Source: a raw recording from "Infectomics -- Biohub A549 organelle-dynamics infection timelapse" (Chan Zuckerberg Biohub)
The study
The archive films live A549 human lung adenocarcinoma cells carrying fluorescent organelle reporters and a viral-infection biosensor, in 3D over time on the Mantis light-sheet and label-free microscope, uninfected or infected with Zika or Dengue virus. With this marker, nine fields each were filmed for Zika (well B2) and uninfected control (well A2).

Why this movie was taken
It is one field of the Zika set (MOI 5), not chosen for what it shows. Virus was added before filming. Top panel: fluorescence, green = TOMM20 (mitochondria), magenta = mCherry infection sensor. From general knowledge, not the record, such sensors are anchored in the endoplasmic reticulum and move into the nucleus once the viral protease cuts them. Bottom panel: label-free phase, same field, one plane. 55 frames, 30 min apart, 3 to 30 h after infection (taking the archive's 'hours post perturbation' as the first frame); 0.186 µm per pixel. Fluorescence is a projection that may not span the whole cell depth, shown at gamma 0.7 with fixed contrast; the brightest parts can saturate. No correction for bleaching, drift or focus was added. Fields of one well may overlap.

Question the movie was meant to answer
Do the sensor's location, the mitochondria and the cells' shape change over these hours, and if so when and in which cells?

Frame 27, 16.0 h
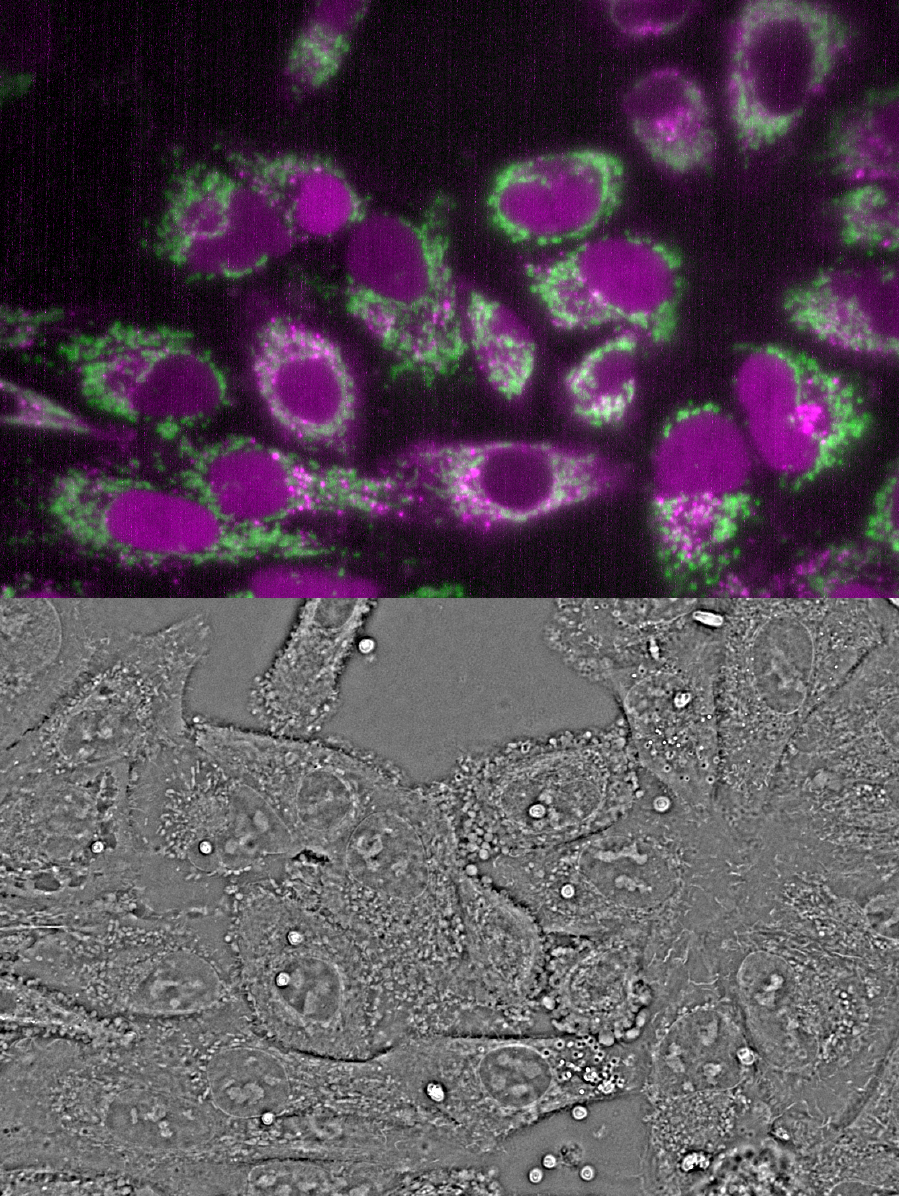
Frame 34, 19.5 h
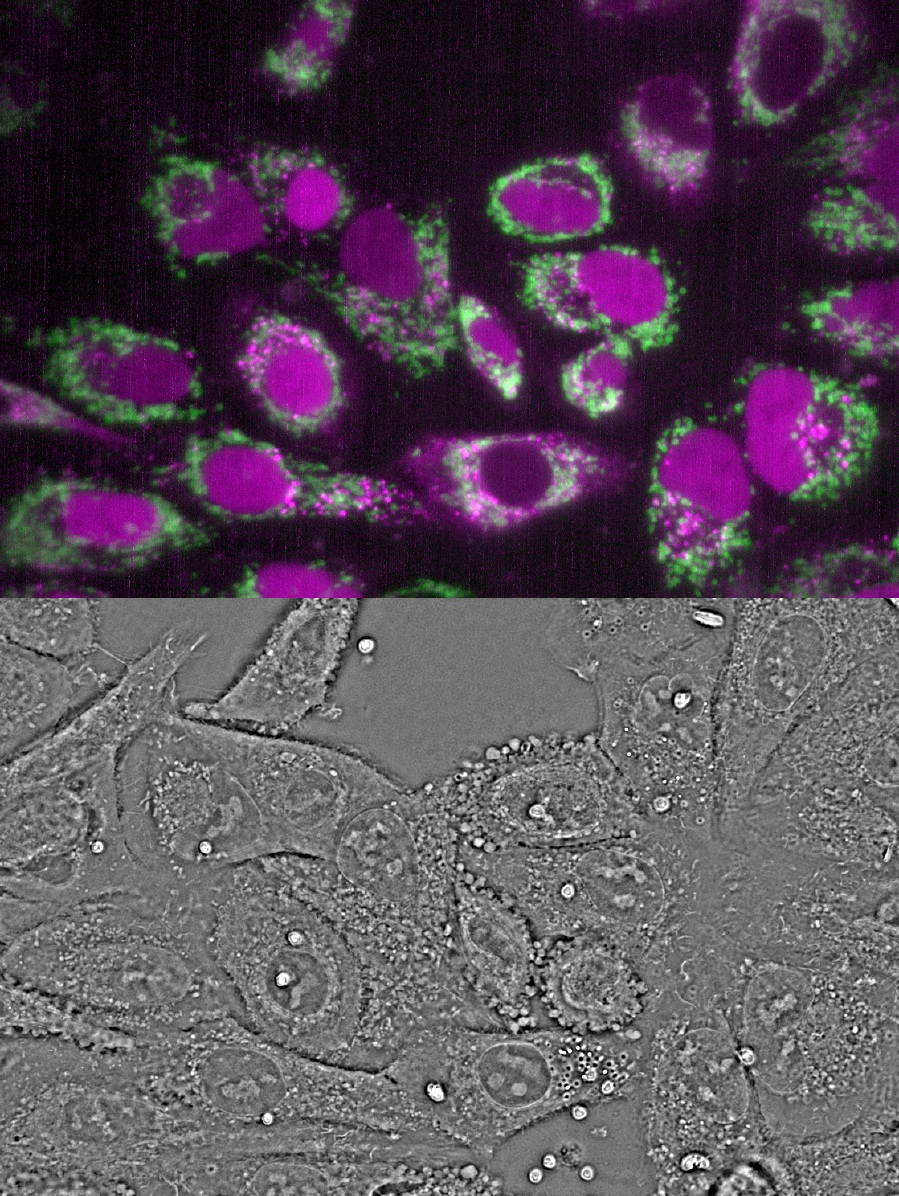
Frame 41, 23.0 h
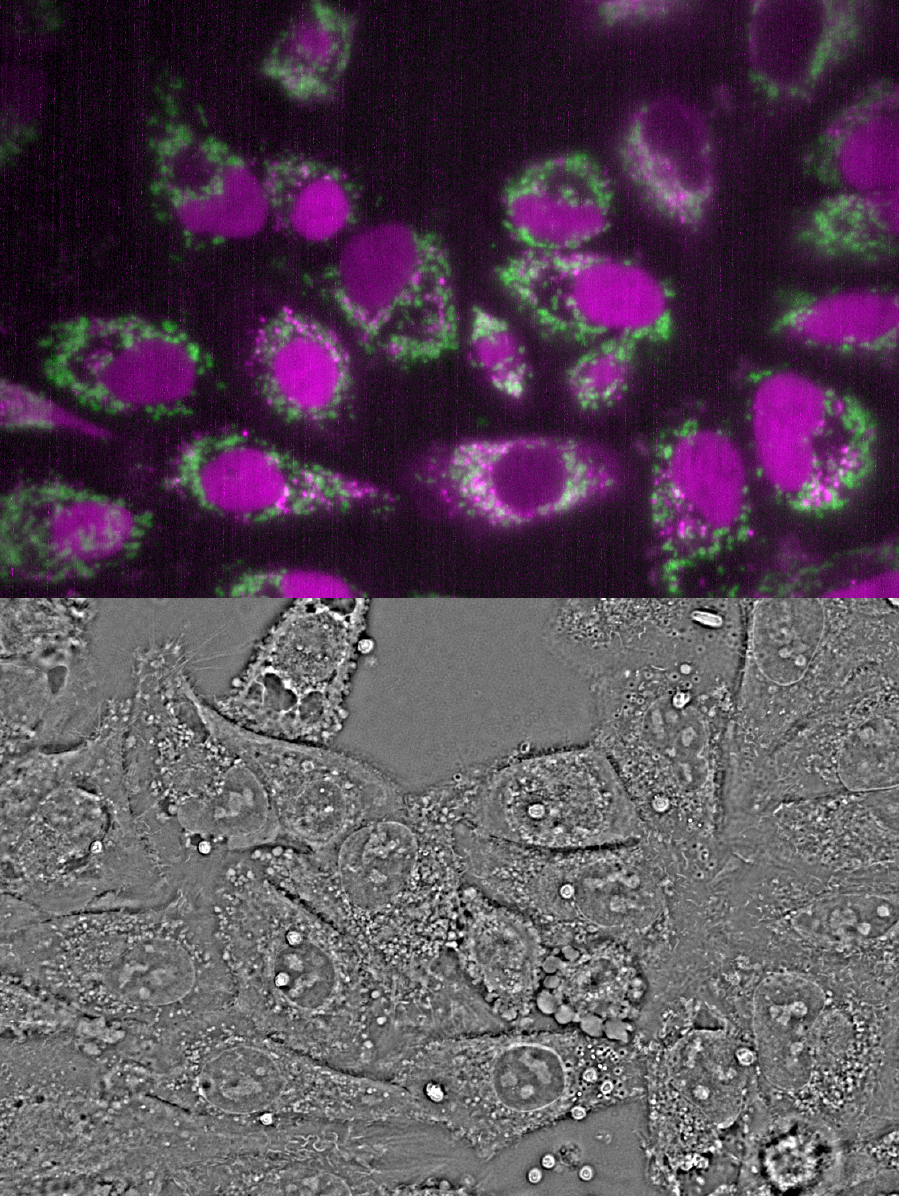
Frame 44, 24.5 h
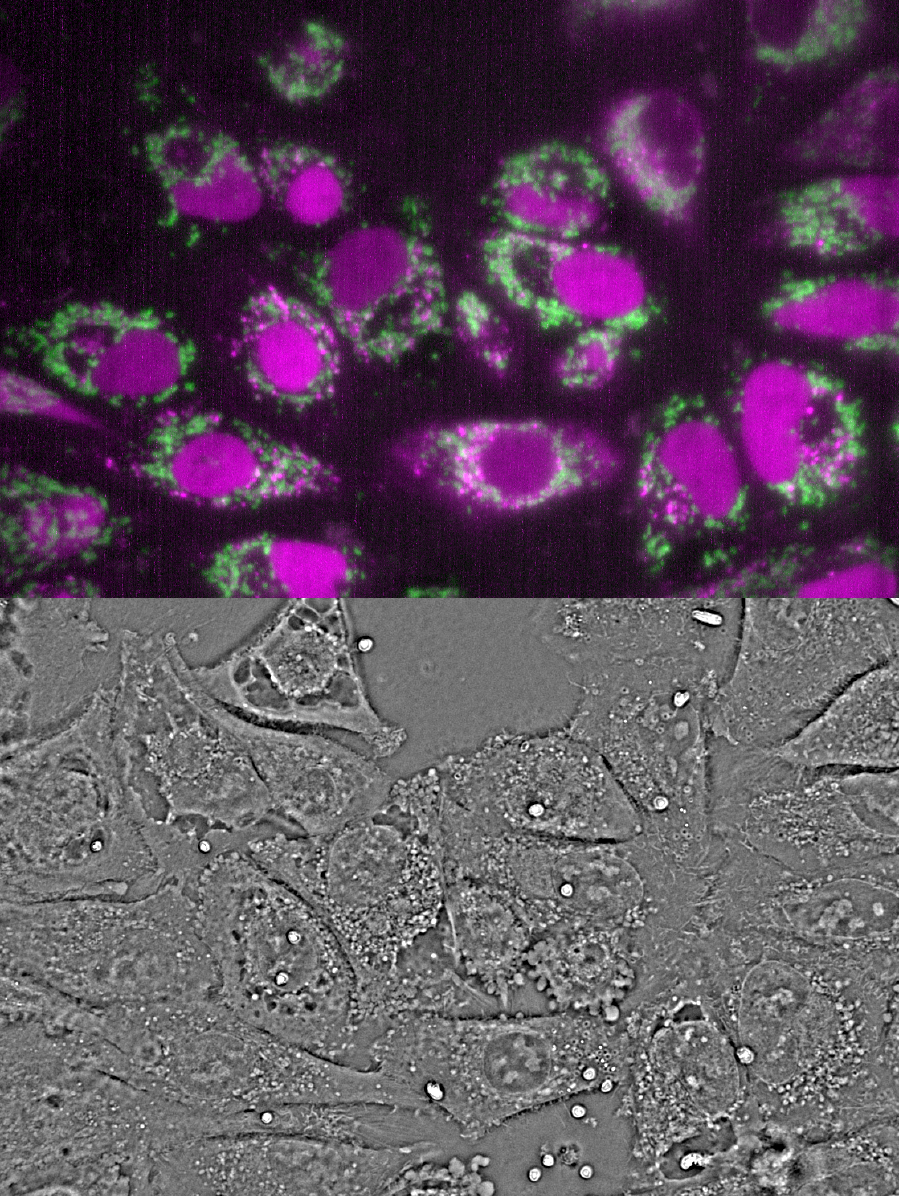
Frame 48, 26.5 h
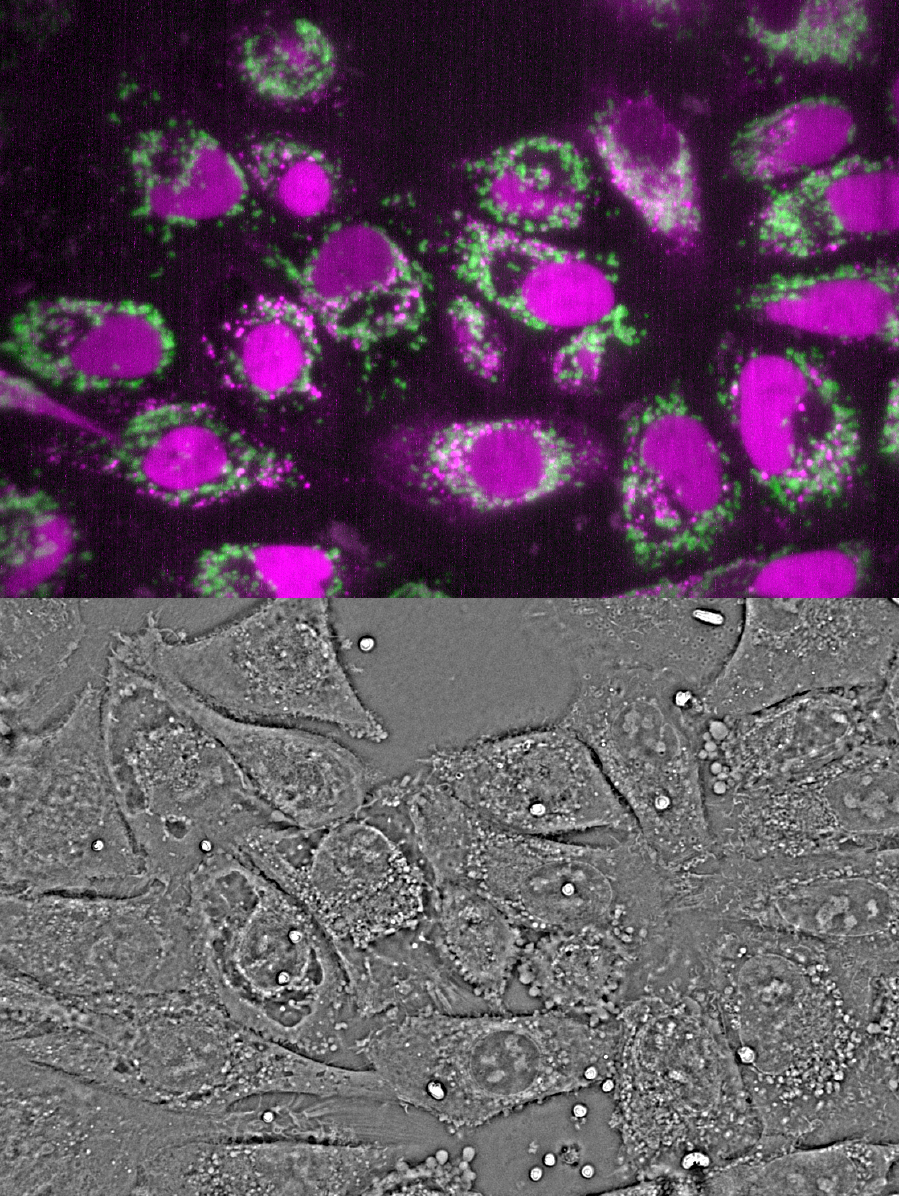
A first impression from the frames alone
Growing juxtanuclear zones, free of mitochondria and diffuse sensor, that flatten or notch the nucleus. Seen: in several cells a rounded zone opens beside a sensor-filled nucleus, TOMM20 and sensor puncta collect at its rim, and the nuclear face turned to it becomes flat or concave for hours. Known: Zika replication compartments gather beside the nucleus in other cells. Inference: the zone may be a replication compartment stiff enough to deform the nucleus. A reorganised Golgi or centrosome region, or a vacuole, is not excluded, and one nucleus was notched already at 3.5 h by a sensor mass.

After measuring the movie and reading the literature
Some Zika cells clear a pocket beside the nucleus
In 9 of about 53 Zika-infected cells, and none of about 67 uninfected cells, a round pocket low in mitochondria and sensor lies beside the nucleus late in the film; it resembles the published Zika replication compartment, but no viral marker was filmed and it was not shown to dent the nucleus.

Two tests the claim needs are missing: markers for virus, ER, Golgi or centrosome, and nuclear shape in 3D with tracked controls. What the zone is, and what it does to the nucleus, are therefore inferred.

The zones themselves are seen. At frame 50, 9 of about 53 sensor-positive cells in three Zika fields have a clear rounded area beside the nucleus, low in TOMM20 and sensor and rimmed by mitochondria. None of about 67 cells in three control fields does; about 8 infected and 2 control cells are doubtful. This count was not blind. A shuffled grey-tile score agrees only weakly: 5 of 18 against 0 of 18 tiles (p = 0.045), or 8 against 2 with doubtful ones (p = 0.06). All infected fields come from one well.

In three measured cells the cleared zone is about 6-9 µm across; it grows in two, not in the third. Phase shows granular contents rather than a clear vacuole. In two of the three, the site starts sensor-rich and darkens while the nucleus brightens. The fluorescence projection may miss depth, so some absence of mitochondria could be geometric, but persistence for hours and the phase image argue against that as a full explanation.

The claim that the zone deforms the nucleus fails its timing test. Notches deepen in 0 of 3 measured nuclei: one stays near 3.3-3.9 µm until 26.5 h, with one outlier, then falls to 2.1; one falls from 3.4 to 1.9; one is never above 0.93 µm. The two notched nuclei were misshapen earlier. Only three of the nine zones face a clearly concave nucleus, and flat nuclear faces occur in controls. A compartment hidden under the early sensor mass could still have bent them, so the idea is unsupported rather than excluded.

The best explanation, about 75 % likely, is the Zika viroplasm. PMC8699624 describes it beside the nucleus in 79 % of infected SNB19 cells at 24 h, with the nucleus 'typically distorted into a concave bean-like shape'. PMC13288479 shows one-sided Zika clusters in A549 cells, and PMC10754076 shows compartments forming live. Against it stand the lower frequency here and the West Nile mitochondria in PMC13288479, which gather with the cluster. The main rival is the normal centrosome and Golgi region exposed as mitochondria fragment.

The dataset has no paper. Not found in the passages read: mitochondrial clearing and the order of events in single cells. With two or three cells this adds little. Verdict: a known feature of Zika infection, probably, seen live; its effect on the nucleus is not shown here.

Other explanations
(1) Normal centrosome/Golgi region beside an already indented nucleus, exposed when mitochondria fragment and the sensor leaves: 16 % as sole cause. For: indentation came first in 2 cells; control nuclei also show flat faces toward a perinuclear mass, for example two in field_A_2_001001 and one in field_A_2_000001, the last with a sensor-rich core. Against: 0 of about 67 control cells has the cleared, ringed zone. Overlaps the best explanation, since the viroplasm is built round centrosome and Golgi.
(2) Vacuole or swollen ER: 5 %. Against: granular phase contents in the left cell; vacuoles elsewhere in the well look clear.
(3) Projection or focus artefact: 4 %. The projection may miss depth, so mitochondria above or below could be absent from it, and focus varies (about frame 40). Against: zones persist for hours, move with the cell, and one is plain in the separate phase plane.
(4) Aggresome-like body: compatible with the best explanation (PMC13288479).

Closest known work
NEAREST: PMC8699624 (opened). Zika in SNB19 astrocytoma cells condenses the ER into one toroidal or spherical viroplasm beside the nucleus (79 % of infected cells at 24 h), and 'the nucleus is typically distorted into a concave bean-like shape adjacent to the viroplasm'; text cites its Figure 1a-e,h and Movie S1, not viewed. Same: place, time, concave nuclei. Differs: other cell line, stained ER and viral proteins. Left as new, in the passages read: mitochondrial clearing, and following one cell for hours.
PMC13288479 (opened): in A549, Zika and West Nile replication vesicles cluster on one side of the nucleus at the MTOC in a vimentin cage by 30 h. Differs: West Nile mitochondria condensed and colocalised with the cluster.
PMC10754076 (opened): live super-resolution of perinuclear main replication compartments, 50-300 µm²; ER label.
PMC13517270 (opened): NS3 alone makes a similar structure; the toroid depends on strain.
PMC9640912 (opened): live ER-anchored sensor in dengue; nuclear signal from about 8 h, perinuclear ER signal rises.
PMC7381349 (opened): Zika fragments mitochondria.
PMC10766649 (opened): SUN2, cytoskeleton and replication organelles; no indentation in passages read.

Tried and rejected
Automatic tracking by largest inscribed dark circle slipped onto background, neighbours and nuclei; replaced by hand-placed centres, which are subjective. Nuclear solidity from that tracker leaked; discarded. Upper-gap cell not measurable. Left-cell notch at frames 22-32 and the frame-55 point of the cell below (misplaced centre) are discarded. My first draft said the notches became shallower as zones cleared; in the indented cell depth hardly changed until the last 3 h, so this is narrowed to 'did not deepen'. A per-cell count was added; cells cut by the edge or out of focus make denominators approximate. Frequency of notched nuclei in controls was not measured, since control nuclei hold too little sensor to outline.

